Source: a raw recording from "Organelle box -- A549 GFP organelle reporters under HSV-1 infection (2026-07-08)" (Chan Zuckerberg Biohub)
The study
Live A549 human lung adenocarcinoma cells, each well carrying one GFP-tagged organelle marker, were left uninfected or infected with mCherry-tagged herpes simplex virus 1 (HSV-1) at MOI 3 and imaged on a spinning-disk confocal.

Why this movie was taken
It is one of 32 infected fields (wells B3, C3) with this marker; 18 uninfected fields (wells A3, D3) are the controls. The collection records organelles, cell shape, nuclei and viral signal together over time. Nobody chose this field for what it shows. Top left: GFP-TOMM70, mitochondrial outer membrane, a maximum projection that may not span the whole cell depth. Top right: label-free phase, one plane, reconstructed from brightfield. Bottom left: viral mCherry, which fills infected cells, one plane. Bottom right: Hoechst (DNA), one plane. Seven frames, at 0, 3, 6, 9, 12, 15 and 18 h after virus was added; 0.351 µm per pixel. Fluorescence is reduced in size and shown at gamma 0.7 with fixed contrast; the brightest parts can saturate. There is no correction for bleaching, drift or focus, and cells can move, divide or detach unseen between frames.

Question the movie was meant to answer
Do mitochondria, cell shape, nuclear DNA staining and viral signal change over 18 h after HSV-1 is added, and if so when and in which cells?

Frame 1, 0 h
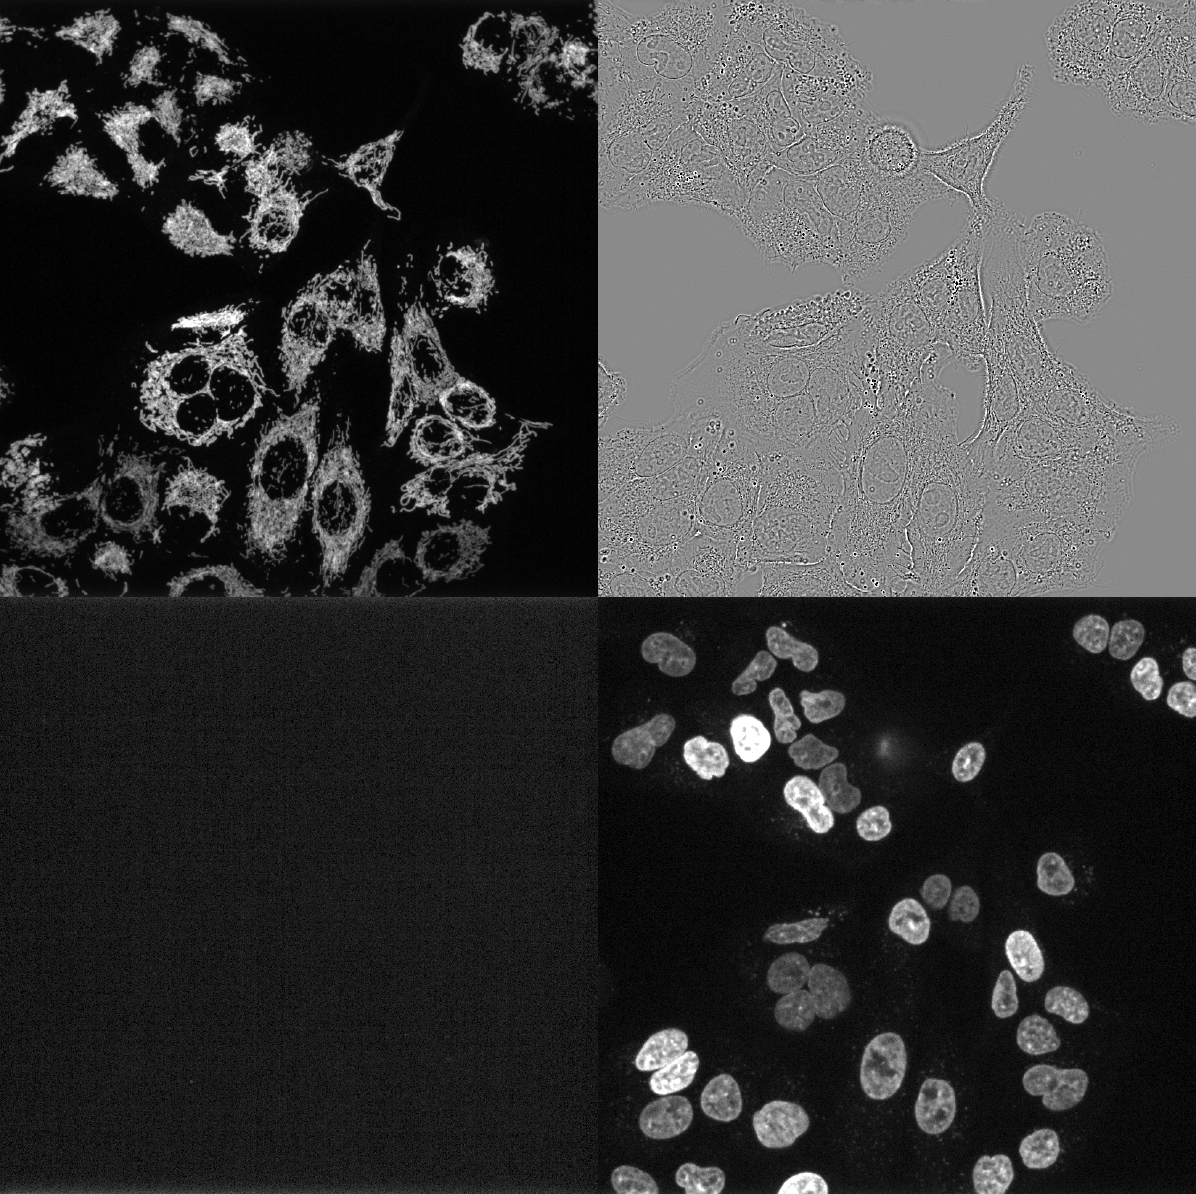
These A549 cells are epithelial-like lung carcinoma cells growing as flat, contacting islands with open substrate between them. TOMM70, an import receptor on the mitochondrial outer membrane, outlines their mitochondria, which fuse, divide and travel along microtubules while supplying ATP and hosting antiviral and death signalling. HSV-1 is known to deliver its DNA through nuclear pores, express genes in immediate-early, early and late waves, and build replication compartments that displace host chromatin. The experiment asks whether and when each cell makes viral mCherry, and whether mitochondria, cell shape and DNA change with it. At MOI 3, random arrival would leave about 5% of cells without an infectious particle, and the others need not start together.

At 0 h no cell shows mCherry above background, as expected before viral gene expression; entering particles could still be present undetected. Mitochondria form threads and networks, dense around nuclei and sparser toward the edges, with marker level differing between cells. Most nuclei are smooth ovals or lobed, with textured chromatin; one cell encloses three nuclei within one mitochondrial network, probably from earlier failed division or fusion, so multinucleation here predates infection. One rounded cell sits partly above the focal plane, perhaps mitotic or loosely attached. These differences form each cell's baseline.

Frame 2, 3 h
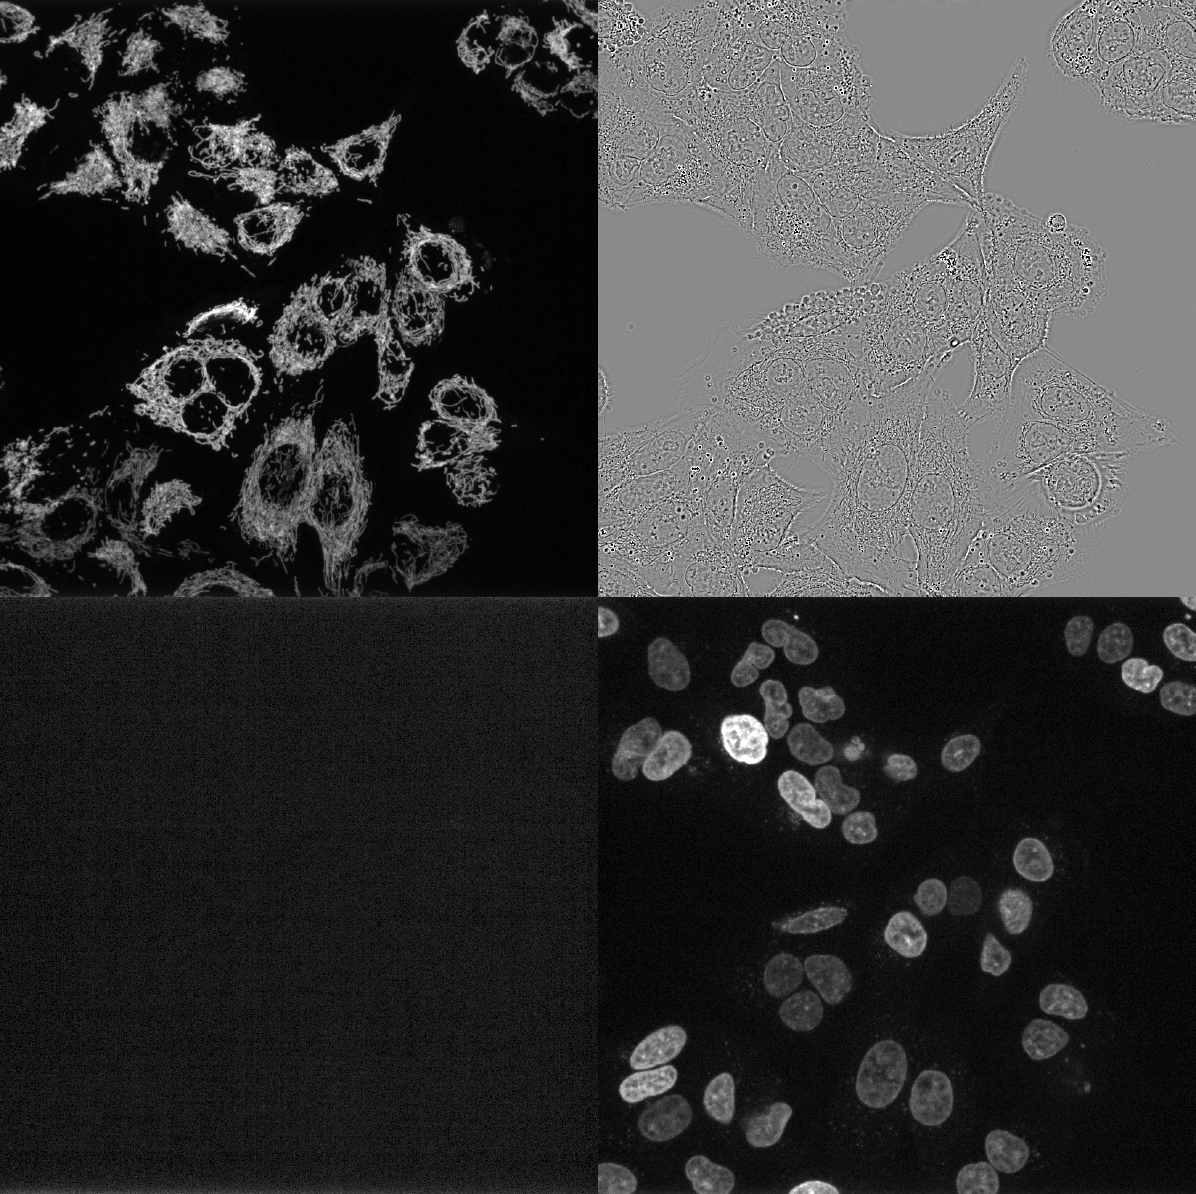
The cells are still in a phase without detectable viral expression: no cell shows mCherry above background at 3 h. HSV-1 immediate-early transcription is known to begin within this time, so genomes may already be active without yet yielding enough reporter, and infected cells cannot be identified.

Mitochondria remain threadlike and perinuclear, including in the trinucleate cell, with no widespread fragmentation or collapse. Cells keep migrating and reshaping, opening a gap in the right-hand island. The rounded cell has given way to spread cytoplasm with a small nucleus and a smaller, lobed DNA body nearby, perhaps unequal or faulty division products, though division itself was not caught. Another cell, in the right-hand island, has rounded, and its lobed nucleus has left the Hoechst plane, consistent with mitotic entry or loosened attachment.

Many nuclei stain more weakly, probably through bleaching, dye redistribution or focus. One nucleus in the central cluster is especially faint and smooth, but without mCherry this cannot be called viral chromatin remodelling.

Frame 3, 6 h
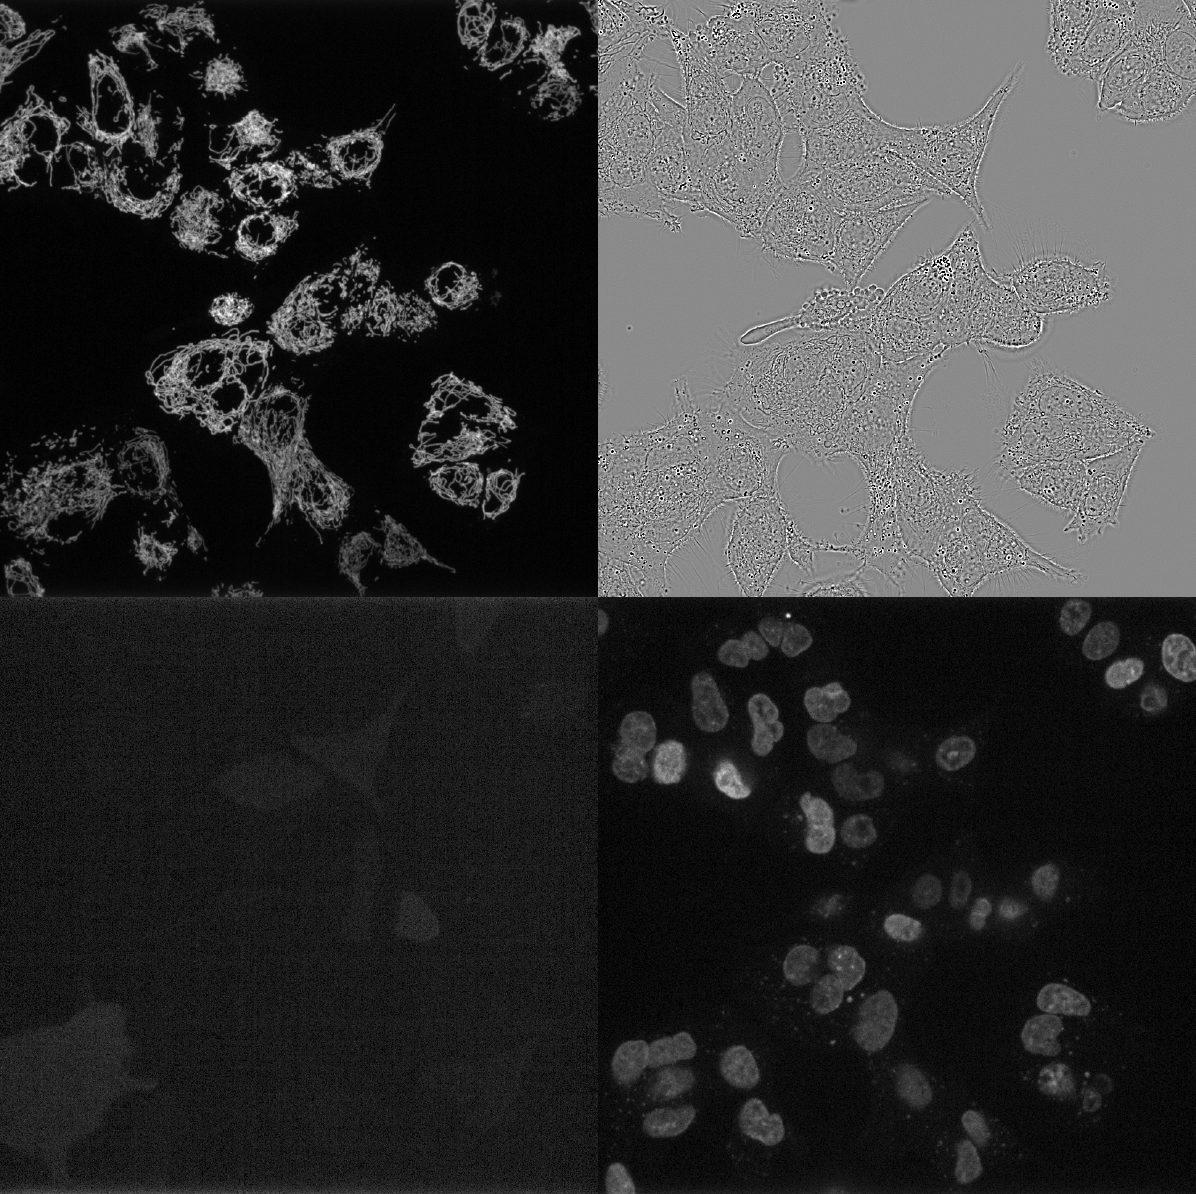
Viral gene expression has become detectable in a minority of cells, while the cells across the field are pulling in. Weak mCherry fills a large patch in the lower-left island, perhaps more than one cell, a small cell and, more faintly, an elongated neighbour in the central cluster, the spiky cell and a separate neighbour in the upper island, cells at the upper right and, barely above background, the right-hand island. Patchy onset fits differences in genome dose and in how soon genomes become active; cells still dark may be infected.

Cells now cover about 64% of the field, down from 70% at 3 h. Retracting edges leave fine fibres on the substrate and gaps between islands, whereas uninfected fields spread over the same interval. mCherry-dark cells retract too, so weakened adhesion or altered actin probably comes before detectable reporter, though well differences are possible. Above the trinucleate cell, an elongated cell has contracted into a compact, knobbly body.

Mitochondria do not yet follow one pattern: the small mCherry-positive cell and the lower-left patch have many short pieces, while the spiky cell and the mCherry-dark trinucleate cell keep long threads. Two adjacent mitochondrial networks with small nuclei replace the rounded cell of the right-hand island, supporting mitosis. Hoechst has fallen to about 40% of its starting level, against 60–70% in uninfected fields, so bleaching shared with controls does not explain all of it.

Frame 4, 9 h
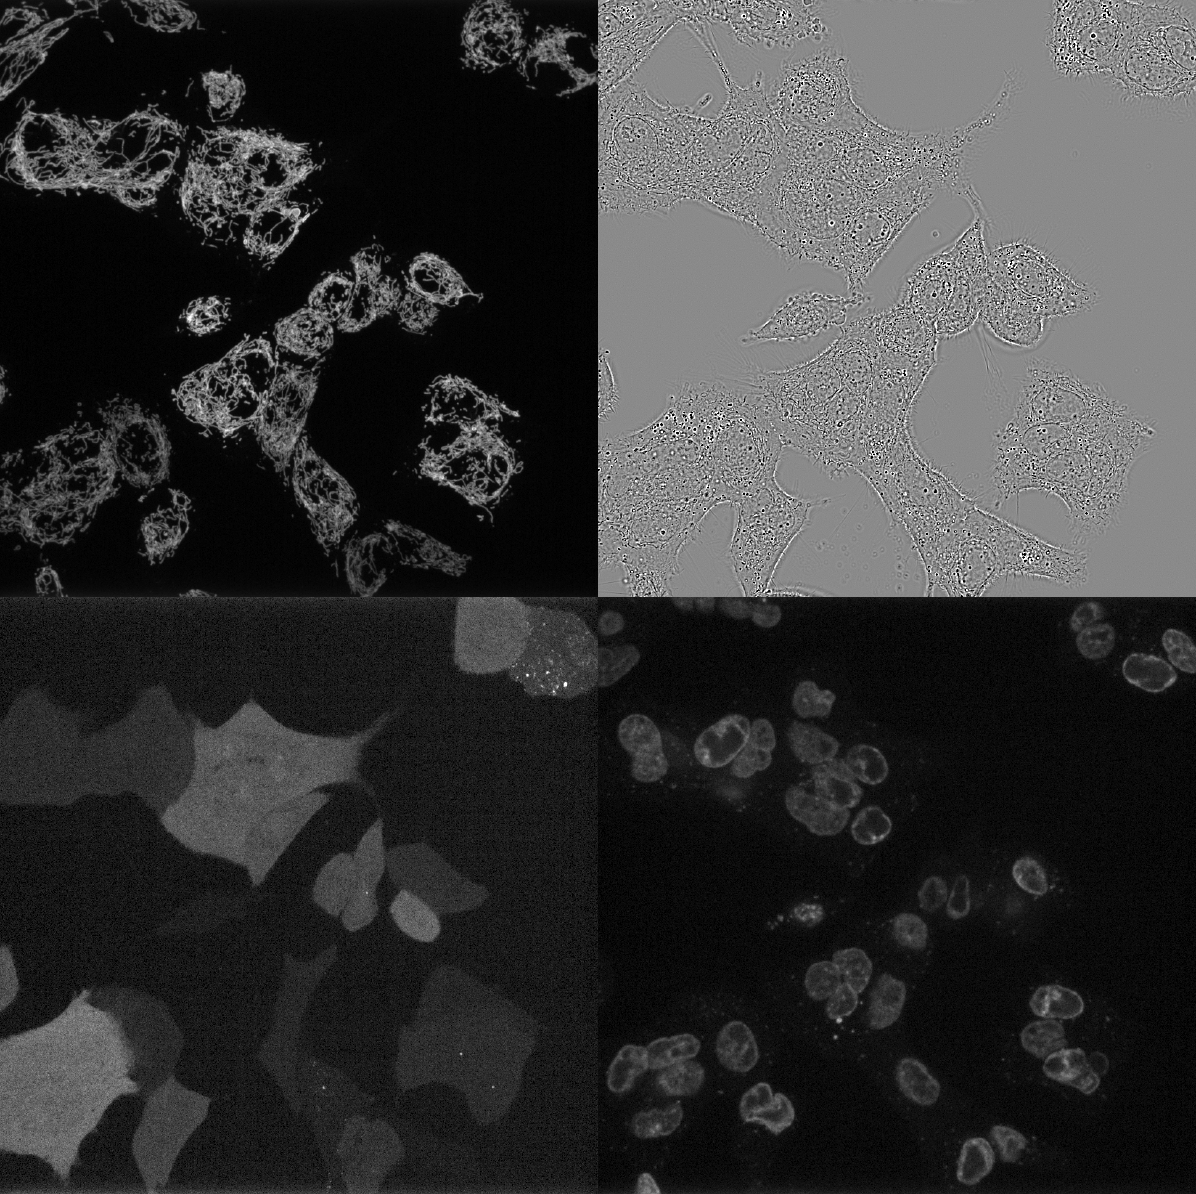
Viral gene expression has spread to most cells by 9 h. mCherry is brightest in the lower-left patch, one of the first to switch on, and still undetectable in the trinucleate cell, so start times remain staggered. Retraction has gone further: cells now cover about 59% of the field, down from 64% at 6 h, while uninfected fields keep spreading.

Many nuclei now have a Hoechst-rich rim around a darker interior, which fits viral replication compartments pushing host chromatin outward. One of the clearest lies in a weakly mCherry-positive cell of the upper island, so reporter level does not predict nuclear stage. The trinucleate cell's nuclei keep their texture.

Some neighbours have probably fused. The spiky cell and its neighbour were separate mCherry territories at 6 h, divided by a darker gap and a phase boundary; they now form one evenly bright patch around several nuclei. In the right-hand island the boundaries around the two probable daughter cells have gone and the mitochondrial networks run together. HSV-1 glycoproteins can drive such fusion, though overlap is possible. A sharp mCherry step at the spiky patch's edge shows that other neighbours stay separate.

Mitochondria remain largely threadlike, and the lower-left patch has longer threads than at 6 h, arguing against progressive fission. The compact, knobbly cell has respread with faint mCherry, so its contraction was reversible.

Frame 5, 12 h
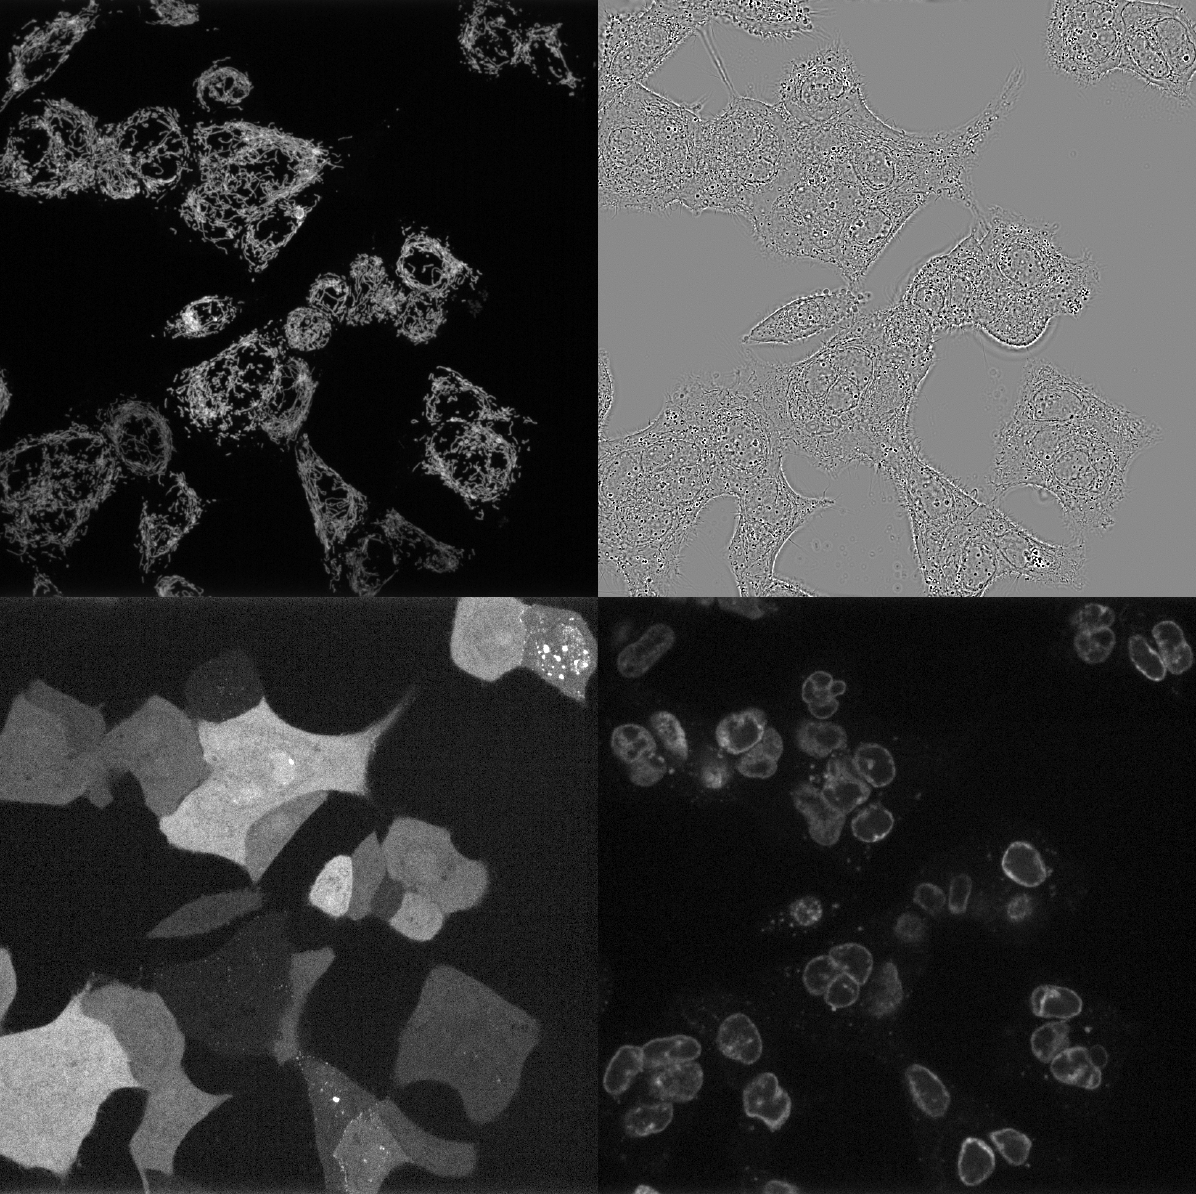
Viral expression is now accelerating at different rates from cell to cell, and mitochondria have begun to shorten. One small cell at the left of the central cluster has jumped from moderate mCherry to among the brightest, while the right-hand island has risen only modestly. The trinucleate cell has joined as a late starter with faint, punctate mCherry, yet its three nuclei already have Hoechst-rich rims around darker interiors. It has probably begun replicating viral DNA, again showing that reporter level is a poor guide to nuclear stage. Rims are now clearer in many other nuclei.

Mitochondria show the clearest new change. Mean connected length has dropped by about a fifth across the field since 9 h, against less than a tenth in uninfected fields. The trinucleate cell's long threads have broken into nearly twice as many pieces while a sharp mCherry step still separates it from its brighter neighbour, so shortening began before any visible mixing. Fission outpacing fusion would explain it. Other cells still have many threads, and dense patches mark one end of the respread, now spindle-shaped cell and the spiky patch's tip, perhaps from altered transport.

Sharp mCherry steps between neighbours, including several that have emerged in the upper island, show that many cells remain separate. The spiky patch and the right-hand island stay even across several nuclei. Bright mCherry bodies in the upper-right cell may be reporter aggregates or lysosomes.

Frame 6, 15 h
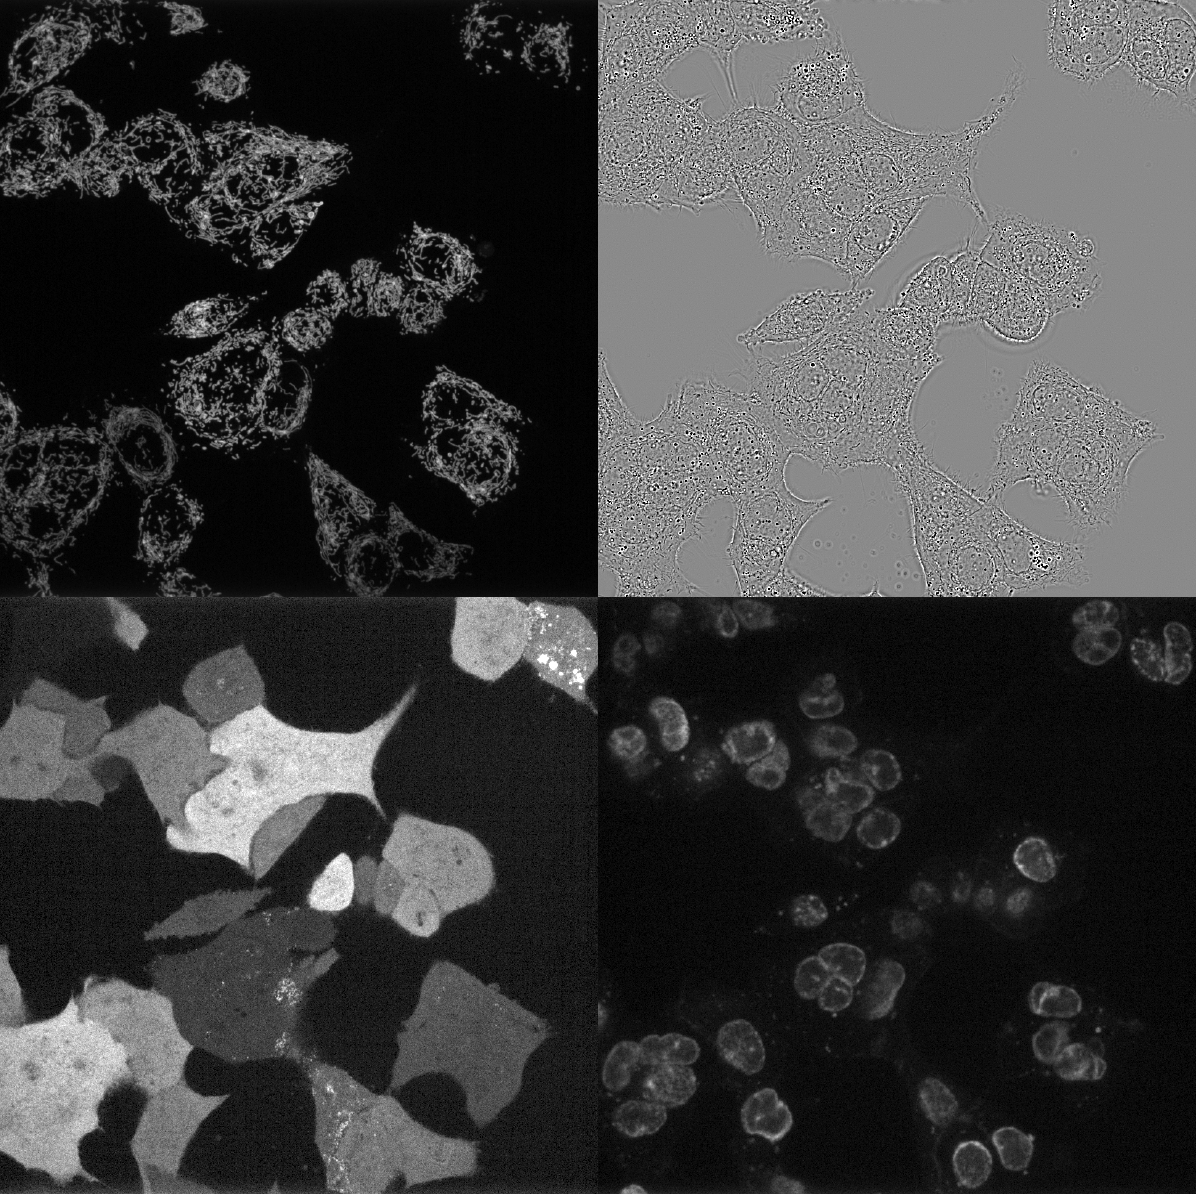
Viral expression keeps building, and neighbouring cells may be losing the membranes between them. The brighter neighbour beside the trinucleate cell kept its nucleus, yet most of its separate mCherry territory has become continuous with the trinucleate cell, leaving a small strip and clusters of bright puncta along their border. In the lower island, three territories that differed clearly at 12 h now have nearly equal mCherry, with a line of puncta along one former border. Mixing of cytoplasm by glycoprotein-driven fusion would explain both, although overlap or movement through the single plane remains possible. Sharp steps persist in the central cluster, so fusion is not general.

The cell above the spiky patch has risen from faint to moderate mCherry, and one at the upper edge has gone from barely detectable to bright, two more late starters. Hoechst rims persist in many nuclei, though one at the upper right now looks beaded rather than smooth, and the cells stay attached.

Mitochondrial shortening continues in the trinucleate cell, and mitochondria across the field are on average shorter than at 12 h, though many cells keep some threads. The upper-right pair looks sparser, perhaps from focus. The dense patches in the spindle-shaped cell and at the spiky patch's tip have dispersed, favouring reversible redistribution, but a compact, ring-like mitochondrial body in the triangular cell bordering the spiky patch, present since 9 h, persists.

